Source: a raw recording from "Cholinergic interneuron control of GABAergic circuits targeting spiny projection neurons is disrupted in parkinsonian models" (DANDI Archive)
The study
The authors examine how striatal cholinergic interneurons, which release acetylcholine, act on GABAergic interneurons that regulate spiny projection neurons, comparing healthy mice with Parkinson's disease models.

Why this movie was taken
It is one of many repeated trials imaging electrically evoked acetylcholine release in control and model mice. This is a control (wild-type male C57BL/6 mouse 1, slice 2, field 4, trial 1): a live 280 µm sagittal slice, striatum, two-photon at 920 nm. GRAB-ACh3.0 is a membrane sensor that brightens when it binds extracellular acetylcholine. Left: fluorescence, fixed contrast. Right: dF/F against the 3 s before the pulse, black -20% to white +150%. The field is a disc 50 µm across (0.13 µm per displayed pixel); black corners and central dot are unscanned. 236 frames run 0 to 12.07 s, about 0.05 s apart. A single electrical pulse is logged at 4.95 s, from a bipolar electrode outside the field. Frames are smoothed over three, blurring onset slightly; the right panel is also spatially smoothed, with dim pixels damped. Fine flicker is photon noise. Motion and bleaching are uncorrected. Dark areas are not identified in the record, and the view may be rotated or mirrored.

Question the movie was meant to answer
Does the sensor signal change around a single pulse in control striatum, and if so when, where and for how long?

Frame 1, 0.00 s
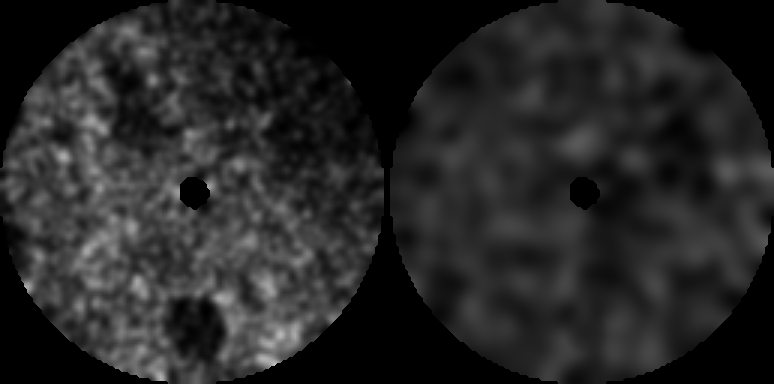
The striatal neuropil is at rest, about five seconds before the pulse, with extracellular acetylcholine at whatever level the slice sustains unstimulated. GRAB-ACh3.0 averages about 7% above its pre-pulse reference, evenly rather than in any one place. Sensor that has not yet faded under the laser explains this offset more simply than extra acetylcholine; the finer mottling is no more than photon noise would give. The baseline glow does not measure the resting level, because it also depends on how much sensor each membrane carries.

GRAB-ACh3.0 coats fine processes too densely packed to resolve, giving a granular mesh. A sharply bounded, roughly 8 µm round gap in the mesh is probably an unlabelled cell body, though a vessel cut across is possible. The broader dim sector may hold axon bundles or simply less sensor.

In striatum generally, cholinergic interneurons are a few percent of the neurons, but their axons branch so densely that almost any patch of neuropil lies near release sites. Many fire spontaneously even in slices. Acetylcholine acts on nicotinic receptors on GABAergic interneurons and dopamine axons, and on muscarinic receptors on spiny projection neurons and the cholinergic terminals themselves, until acetylcholinesterase breaks it down.

The pulse should excite cholinergic axons directly, testing how much they release here, how widely it reaches and how fast it clears.

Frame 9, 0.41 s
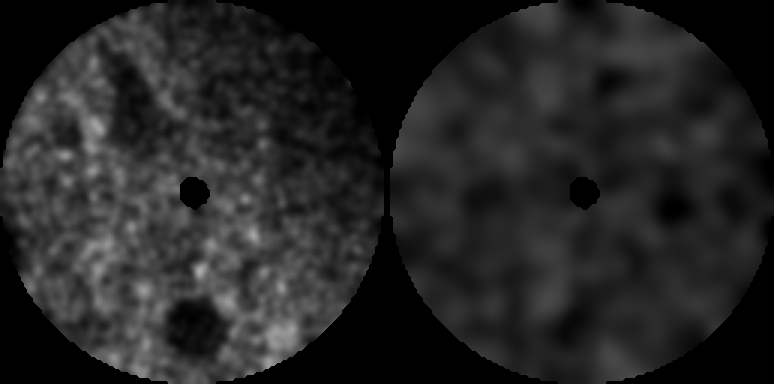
Acetylcholine around these membranes shows no event over these 0.4 s. GRAB-ACh3.0 stays about 5-9% above its pre-pulse reference across the field, and its faint light and dark patches rearrange from frame to frame without growing or spreading, as photon noise would. The shared offset has no local source, so sensor brightness early in scanning is a likelier cause than tonic release. If any cholinergic axons fired spontaneously here, the release was too small, too local or too brief to stand out. Steady tonic release would not show either, because dF/F measures only departures from the baseline.

The gaps in the sensor mesh do persist, so they reflect anatomy rather than noise. Besides the round one, a tapering gap roughly 15 µm long holds its shape and place. It could be an unlabelled cell body narrowing into a thick dendrite, a small vessel cut obliquely, or an axon bundle; its shape alone cannot decide. The tissue is also holding still enough that a later rise in dF/F could be compared with the same neuropil.

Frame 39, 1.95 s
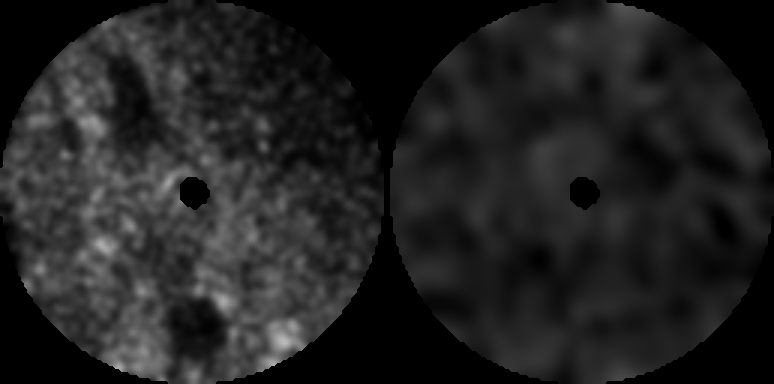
Extracellular acetylcholine still shows no detectable release event over nearly two seconds without stimulation. GRAB-ACh3.0 dims slowly across the whole field, from about 5% above its reference to near zero by about 1.3 s, then levels off. A smooth, field-wide fall soon after scanning begins is probably sensor bleaching or light-driven fading, though a small decline in resting acetylcholine would look the same. Faint patches, including one near the centre of the field at the end of this interval, are no stronger than the flicker elsewhere and do not grow into a lasting rise.

In other striatal slices, cholinergic interneurons often fire a few spikes per second, so two seconds would probably include some spontaneous spikes if their axons here are active. Unsynchronised release from scattered terminals, quickly broken down by acetylcholinesterase, could stay below this noise. The cells supplying this patch may equally be silent; the sensor cannot separate the two.

The same gaps persist in the mesh, so the neuropil has not shifted appreciably.

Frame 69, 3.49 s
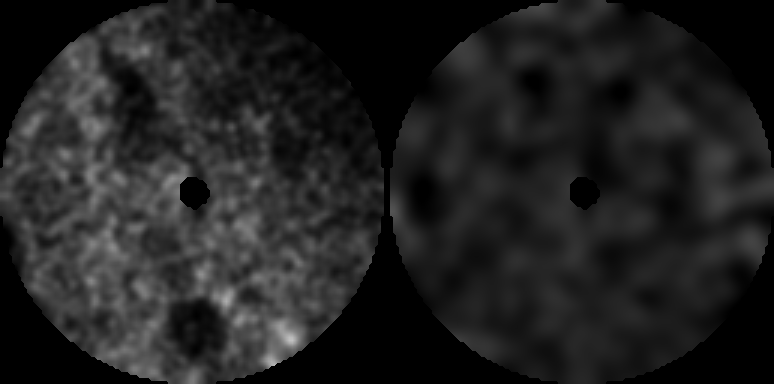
Extracellular acetylcholine still stays at its resting level, with neither a sustained rise nor a sustained dip in GRAB-ACh3.0 across the neuropil. The missing dip adds something: if tonic release were keeping part of the sensor bound, a shared pause in cholinergic firing should let acetylcholinesterase clear the transmitter and dim the whole field. No such dimming appears, so either release here is steady or too little acetylcholine is bound for its loss to show.

The patches toward the edge of the weakly labelled side come and go, and are probably noise, since a small fluctuation there is divided by a low baseline. Local release cannot be excluded, but none of them builds or spreads.

This interval lies within the reference period, so its average is held near zero by definition; the useful evidence is the lack of any visible trend within it. The neuropil's gaps also stay in place.

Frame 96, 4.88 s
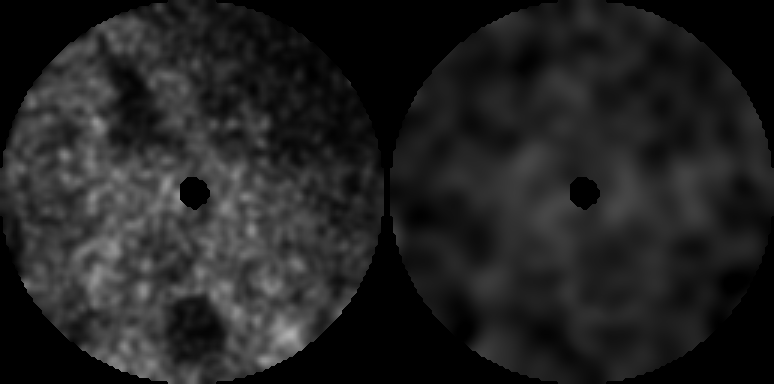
Extracellular acetylcholine stays at its resting level almost up to the pulse, with no GRAB-ACh3.0 change that builds or persists across the neuropil. The field dims by only about 2%, as slow bleaching would give. The slice has therefore shown no detectable synchronised release in nearly five seconds, so a rise locked to the pulse would be hard to put down to spontaneous firing of cholinergic interneurons.

In the last frame, just before the logged pulse, the sensor looks brighter in a broad, soft patch around the middle of the field. The innermost neuropil averages roughly 10-20% above baseline, which is beyond flicker for an area that size, while the neuropil near the edge has not changed. The three-frame smoothing is probably bringing in the first milliseconds after the pulse. It should not be read as acetylcholine released ahead of the stimulus. If it is the start of evoked release, it should strengthen and spread within the next few frames; if noise, it should break up.

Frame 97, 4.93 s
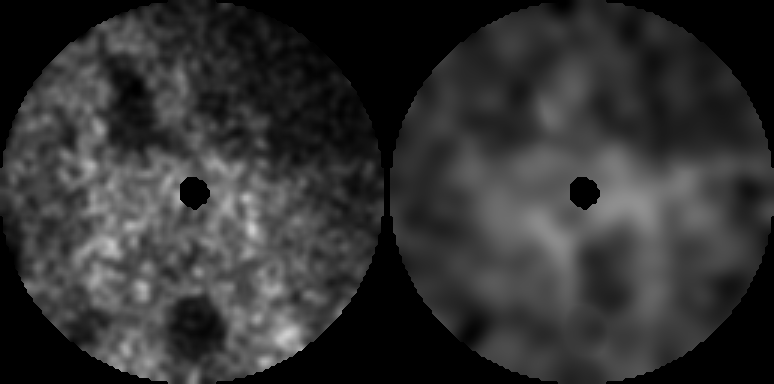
Cholinergic axons are probably now releasing acetylcholine in answer to the pulse. GRAB-ACh3.0 brightens across the well-labelled neuropil in one frame, by roughly 40-50% around the centre but only about 15% near the edge, well above the earlier flicker. The soft patch of the previous note has strengthened and spread as evoked release should, so it was probably the leading edge of this response. The label slightly precedes the logged pulse, but three-frame averaging mixes in later signal, so this is not release ahead of the stimulus.

The lead of the centre over the edge recurs around the same unscanned dot in other control fields, so it more likely reflects when each part of the disc is scanned than acetylcholine spreading outward. Diffusion from one site would probably take hundreds of milliseconds to cover tens of micrometres; many terminals firing together fit better. The brightest bands skirt an oval patch, about 10 µm long, that stays near baseline although it carries sensor; it may have fewer active terminals nearby, or be noise. The weakly labelled sector has barely changed, but its dF/F is damped, so weaker release there cannot be inferred.

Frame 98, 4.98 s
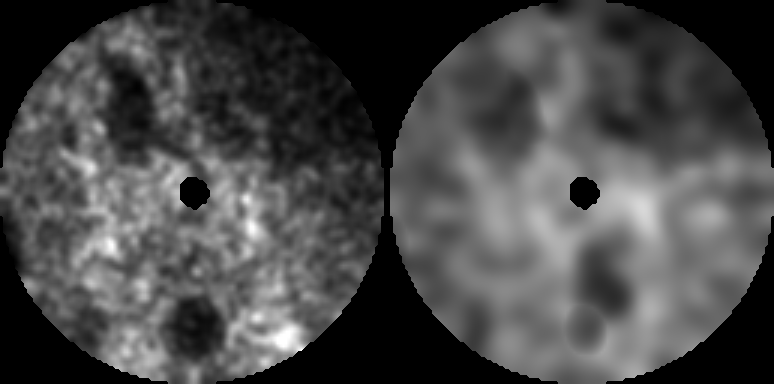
Acetylcholine bound to the sensor is still climbing, as expected if one synchronous volley of cholinergic terminals has filled the extracellular space faster than acetylcholinesterase can clear it. GRAB-ACh3.0 dF/F more than doubles in one frame to about 40-70% across the well-labelled neuropil, and exceeds 100% in spots near the centre. The response now also includes neuropil beside the tapering gap. Continued brightening need not mean continued release: sensor binding takes time, and frame averaging stretches the rise.

The neuropil near the edge is catching up with the centre within one frame, as a difference in scan timing would give, and bright areas strengthen in place rather than advancing as a front. This again favours many release sites. The oval patch above the round gap stays near baseline while its surroundings brighten, so noise, which I allowed earlier, is now less likely. It carries sensor, so it may be a cell body with internal sensor that extracellular acetylcholine cannot reach, or a spot with little local release. The weakly labelled sector's own fluorescence has also risen, by roughly a quarter, so some response reaches it, although light from its neighbours could contribute.

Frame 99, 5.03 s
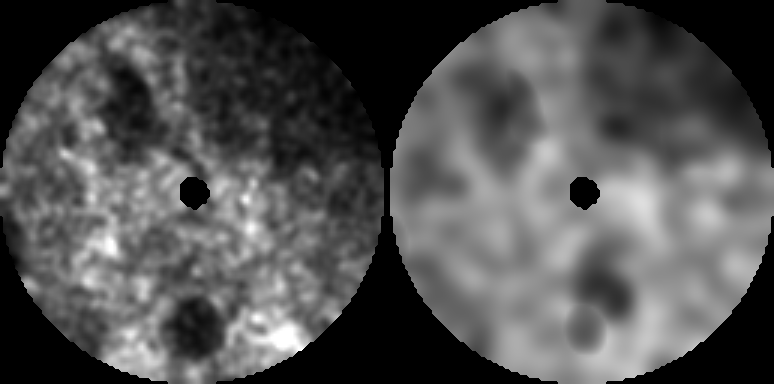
Sensor-bound acetylcholine is still rising, but more slowly, so binding is probably nearing its peak as release from the single volley gives way to breakdown by acetylcholinesterase. GRAB-ACh3.0 dF/F gains roughly 12-15 percentage points over much of the well-labelled neuropil, to around 55-85%, less than in the previous step. Some of this late gain must come from sensor lag and three-frame averaging, so the volley itself may already be over. Partial saturation of the sensor could also flatten the rise.

The strongest area beside the field's centre keeps its place at about 110-120%, while smaller patches toward the field's edge strengthen where they are. Persistent hot spots suggest local differences in release or in responsive surface sensor, though noise still shapes their outlines. The weakly labelled sector's own fluorescence is up by about 30%, less than half the change elsewhere. It therefore seems to respond weakly, although unresponsive background light could dilute its signal.

The oval patch's core stays near 10-20% while its upper margin brightens. Diffusing acetylcholine should have begun to fill a spot that merely lacked terminals, so a cell body holding internal sensor now seems somewhat likelier, but not established.

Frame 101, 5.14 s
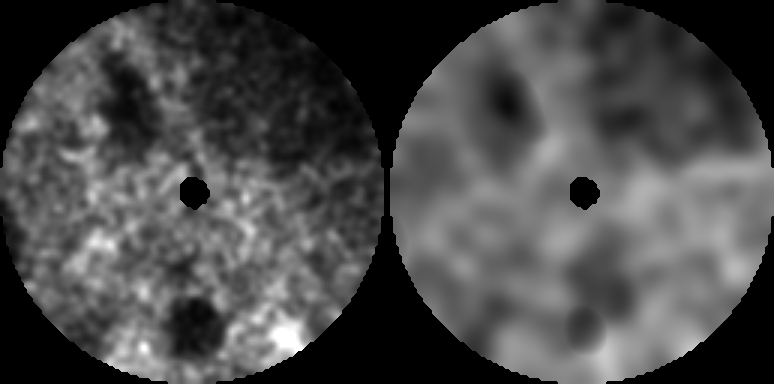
Sensor-bound acetylcholine has passed its peak and is falling, as expected if one brief volley ended and acetylcholinesterase is outpacing any remaining release. GRAB-ACh3.0 dF/F over the well-labelled neuropil drops from about 55-85% to 45-70% within 0.1 s, putting the peak near 5.03 s, roughly 0.1 s after the pulse. Bleaching is an unlikely cause, since nothing this fast occurred before the pulse. The sensor takes time to let go of acetylcholine, so free transmitter may have fallen further than the glow suggests.

The neuropil dims nearly everywhere in place, without an outward-moving front, which favours local breakdown over spread from one source. The strongest area beside the centre falls to about 90%, in proportion to its surroundings, so it shows no sign of clearing acetylcholine at a different pace.

The oval patch's core wavers around 10-20% and barely follows the neuropil. Its small changes are within noise and do not decide between a cell body with internal sensor and a spot that diffusing acetylcholine reaches late.

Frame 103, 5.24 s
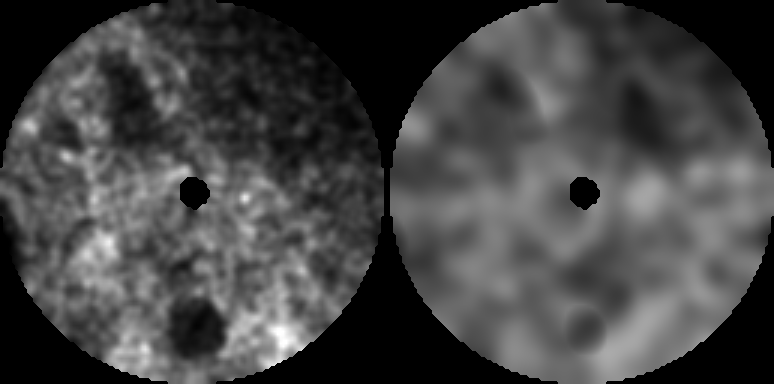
Sensor-bound acetylcholine keeps falling, with no separate second rise. Across the well-labelled neuropil, GRAB-ACh3.0 dF/F slips from a median near 58% to about 49%. This step is smaller than the drop over the previous 0.1 s, so the decline is slowing. Two things could set the slower pace: the sensor's own unbinding, or acetylcholine that is still present because some release continues or breakdown lags. In striatal slices, inhibiting acetylcholinesterase lengthens this sensor's decay after a single pulse (PMC13449880), so the sensor does follow the enzyme's pace and unbinding alone need not explain the glow.

The strongest area beside the centre fades slightly less than its surroundings, staying near 80-85%. It may have received more acetylcholine or clear it more slowly, but its outline still changes with noise.

The oval patch's core stays near 10-25% while its neighbours dim, so it shows no clear delayed filling by diffusion. A dark patch in the weakly labelled sector strengthens only in the last frame and is not yet an event.

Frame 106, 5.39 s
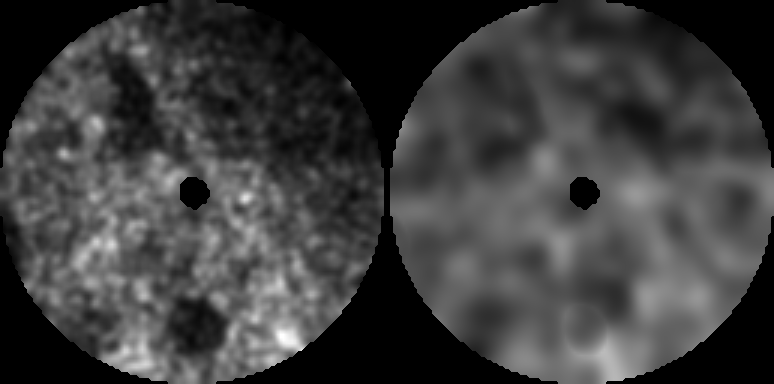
Acetylcholine keeps coming off the sensor, more slowly than just after the peak and with no separate second rise. Across the well-labelled neuropil, GRAB-ACh3.0 dF/F eases from about 49% to 40% over 0.15 s. More than half of the peak signal therefore remains some 0.35 s after the maximum. In three other control recordings from this study the same signal halves within about 0.15-0.25 s, so the sensor can let go faster than this. Unbinding alone is thus an unlikely brake here; acetylcholine probably lingers around these membranes, through continued release or slower breakdown.

The strongest area beside the centre shrinks and fades in place to about 70%, in proportion to its surroundings, so its slightly slower decline was not sustained and gives little support for locally slower clearance. The oval patch's core remains near 10-20%, again without delayed filling by diffusion. The dark patch in the weakly labelled sector deepens briefly and then lightens, so it was probably noise over a dim baseline rather than a local loss of acetylcholine.

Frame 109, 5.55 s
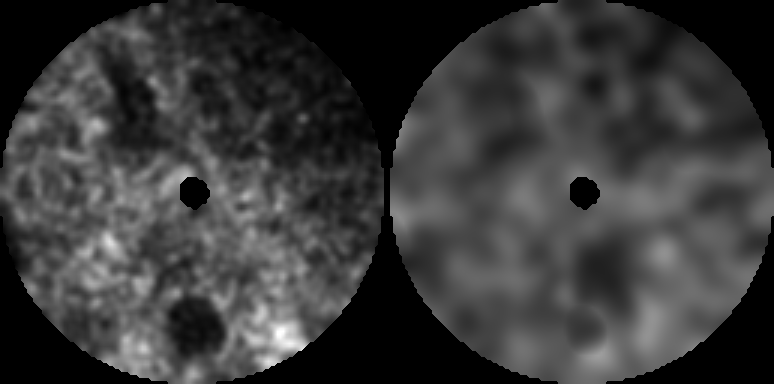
Acetylcholine is still leaving the sensor, and the decline is now at its slowest in proportion to what remains. Across the well-labelled neuropil, GRAB-ACh3.0 dF/F eases from about 40% to 34%, without a rebound. Only now, about half a second after the maximum, has the signal halved. At 0.6 s after the pulse the membranes remain clearly above baseline. Slow unbinding could contribute, but lingering acetylcholine, from weak continued release or slower breakdown, probably sustains part of this shoulder.

The strongest area beside the centre fades to about 50-55%, still roughly one and a half times its surroundings, so the neuropil is dimming in proportion rather than losing its pattern. A small spot nearer the edge stands out in the last two frames, but smoothing makes these overlap, so it is not evidence of fresh release.

The oval patch's core drops back to about 0-10% and contrasts clearly with its neighbours. Its weak response through both rise and decay fits a cell body with internal sensor. The missing delayed filling is weaker evidence than I implied, because acetylcholinesterase could destroy transmitter before it diffuses in.

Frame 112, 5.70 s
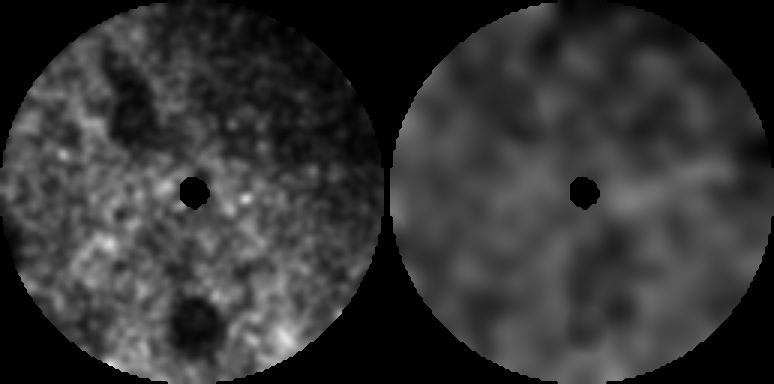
Acetylcholine continues to come off the sensor, and the neuropil shows no separate second rise. GRAB-ACh3.0 dF/F in the well-labelled neuropil slips from about 34% to 28%, small beside the flicker of any one spot but clear across the whole field. About 0.75 s after the pulse, the membranes have still not returned to baseline. Lingering acetylcholine and slow unbinding may both contribute to this tail.

The small spot that stood out nearer the edge fades into its surroundings, so it was not renewed release, and the bright stretch beside the round gap dims too. A band beside the centre stays brighter, at about 50%, so the pattern of stronger and weaker responses outlasts the peak. Its outline keeps shifting, which does not establish locally slower clearance.

The oval patch's core remains near 0-15%. Its contrast weakens mainly because its neighbours are fading toward it, as expected for a region that barely responded, so this stage adds little about whether it is a cell body.

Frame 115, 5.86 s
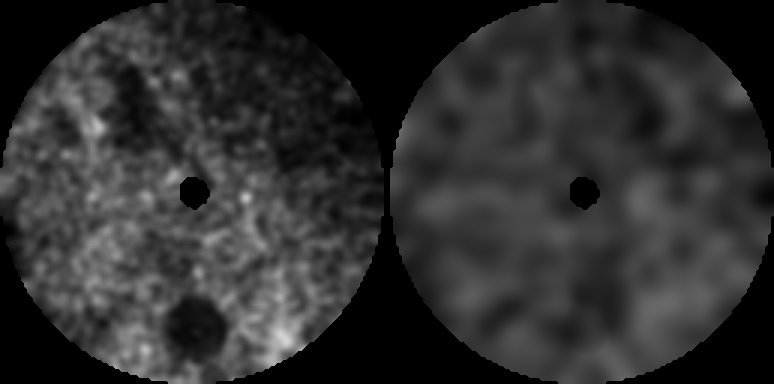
Acetylcholine is coming off the sensor faster again in proportion to what remains, and the neuropil shows no renewed rise. GRAB-ACh3.0 dF/F across the well-labelled neuropil falls from about 28% to 20% in 0.15 s, leaving a small residual 0.9 s after the pulse. A sensor simply losing bound acetylcholine at its own fixed rate should not speed up. This therefore weakens slow unbinding as the cause of the preceding shoulder, and suggests that acetylcholine lingered for a few hundred milliseconds and is now clearing. Weak continued release that has just stopped would fit, but the sensor cannot show its source.

The round gap keeps its 8 µm width to within its usual frame-to-frame variation, and the other landmarks hold their places. A shift of the tissue is therefore an unlikely cause of the faster fall. The oval patch stays near 0-10%, below the 25-35% of the neuropil immediately around it, although noise now blurs its outline toward the round gap.

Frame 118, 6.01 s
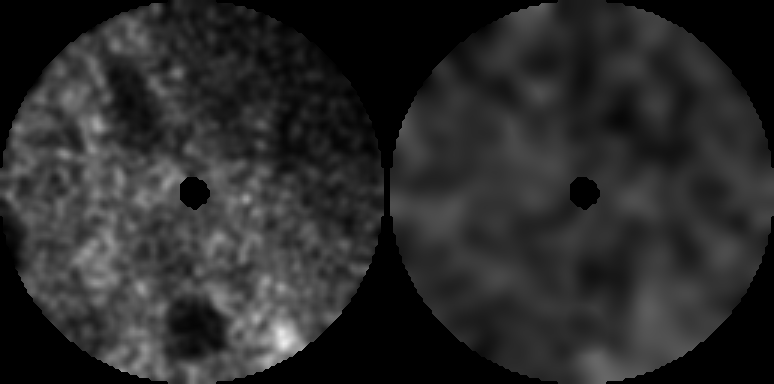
Acetylcholine is still leaving the sensor at the quicker proportional pace, and the neuropil shows no second rise. Across the well-labelled neuropil, GRAB-ACh3.0 dF/F falls from about 20% to 12% in 0.15 s, just over a second after the pulse. Most of the evoked signal is gone. Losing over a third of the remaining signal in so short a time shows that the sensor can release acetylcholine quickly, so the slower fall around 5.4-5.6 s probably reflected acetylcholine that was still present.

The neuropil between the round gap and the field's edge stays slightly higher, near 25-30%, in all these frames. A brightly labelled patch sits within it and looks brighter by the end, so a small change in the membranes being sampled is as plausible as lingering acetylcholine there. The dark patches in the weakly labelled sector shift shape over a dim baseline and are probably noise.

The round and tapering gaps keep their places, so the same neuropil is still being sampled.

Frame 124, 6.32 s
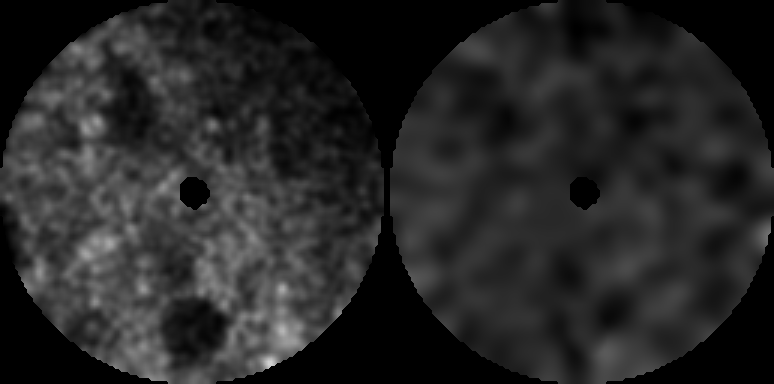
Acetylcholine has now nearly finished leaving the sensor, about 1.4 s after the pulse, and the neuropil still shows no second rise. GRAB-ACh3.0 dF/F across the well-labelled neuropil eases from about 12% to roughly 7%. That is within the flicker of any single spot, but shared across much of the field, so a small residue of bound sensor probably remains. The slow fading seen before the pulse would lower the signal rather than raise it, so it does not explain this offset.

The neuropil between the round gap and the field's edge stays slightly raised at first, then fades towards its surroundings as its bright patch dims. It therefore gives little support for acetylcholine lingering there. A small spot at the margin of the weakly labelled sector brightens for about two frames and vanishes without spreading. The three-frame smoothing makes those frames overlap, so it is probably noise, although one brief local release cannot be ruled out.

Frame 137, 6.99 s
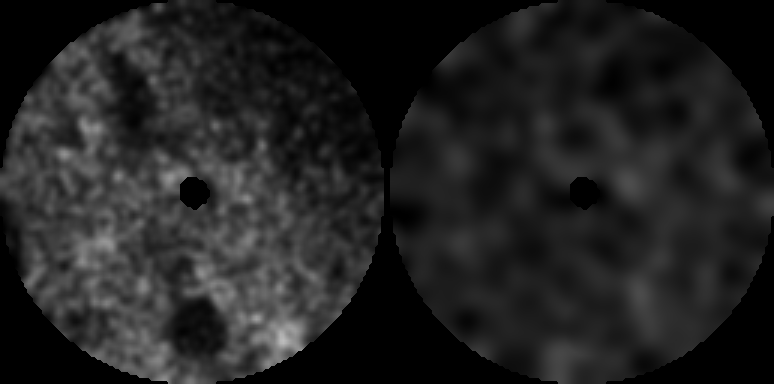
Sensor-bound acetylcholine has now returned to about its resting level, and the neuropil shows no second release. GRAB-ACh3.0 dF/F across the well-labelled neuropil slips from about 7% to near zero. Most of that small loss occurs by about 6.8 s, after which the patches only rearrange. The single pulse therefore raised the signal for roughly 1.5-2 s; free transmitter may have cleared somewhat sooner. The end point is uncertain, because slow drift or bleaching could hide a residue of a few percent.

The field does not settle clearly below baseline. In other striatal preparations, a single cholinergic spike can pause neighbouring cholinergic interneurons through GABAergic inhibition (PMC7547109), but a pause would show here only if resting release kept enough sensor bound. The dark spot beside the unscanned centre recurs without spreading and is too local to suggest one; noise or a slight shift could explain it.

The gaps remain in place, so the return is unlikely to reflect a large change in the tissue sampled.

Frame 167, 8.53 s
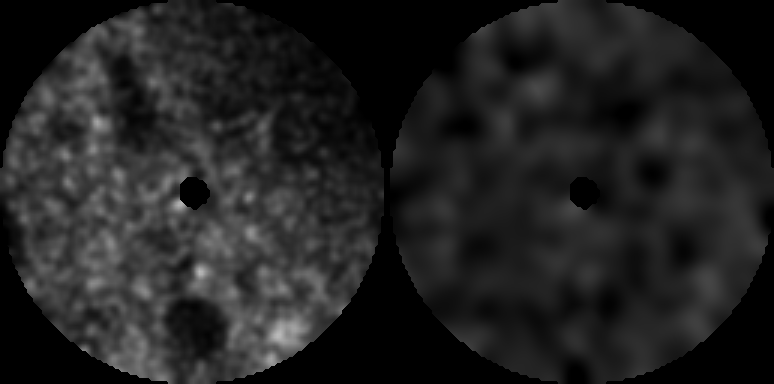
Extracellular acetylcholine stays at about its resting level, with no second release and no sustained dip from 2 to 3.6 s after the pulse. GRAB-ACh3.0 dF/F hovers near zero across the well-labelled neuropil. The light and dark patches, including those toward the edge, change position between frames without growing or spreading, so they are probably noise.

This plateau supports the earlier estimate that the evoked signal was over within about 2 s, because a sizeable slow residue should have kept falling. It also suggests that bleaching is slow on this timescale, although a drift of a few percent would be hidden.

In other striatal preparations, cholinergic interneurons can fire a rebound after a pause. Nothing synchronous enough to detect occurs here, but scattered spontaneous release could have resumed unseen. The round gap and the neuropil's other landmarks keep their size and place.

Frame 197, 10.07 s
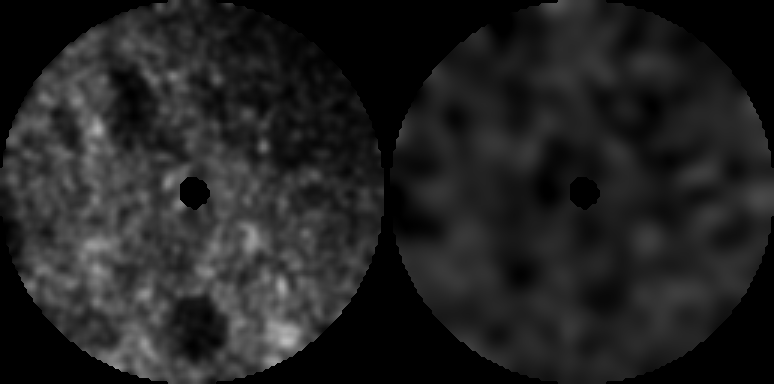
Extracellular acetylcholine remains at about its resting level to 5.1 s after the pulse, with no second synchronised release and no abrupt field-wide dip. GRAB-ACh3.0 dF/F stays within about 3% of zero across the well-labelled neuropil. Dark spots beside the unscanned centre and in the weakly labelled sector appear and vanish without spreading, as noise would. Because the evoked signal took more than a second to fade, another field-wide release of similar size should have left a visible tail even if its onset fell between these frames.

One pulse therefore leaves no detectable lasting change in ambient acetylcholine here. That does not mean the terminals have fully recovered: in other striatal slices, muscarinic autoreceptors and depletion can depress release to a following pulse, and only a second pulse would test that.

The round gap and the rest of the mesh keep their size and place, so the flat signal comes from the same neuropil.

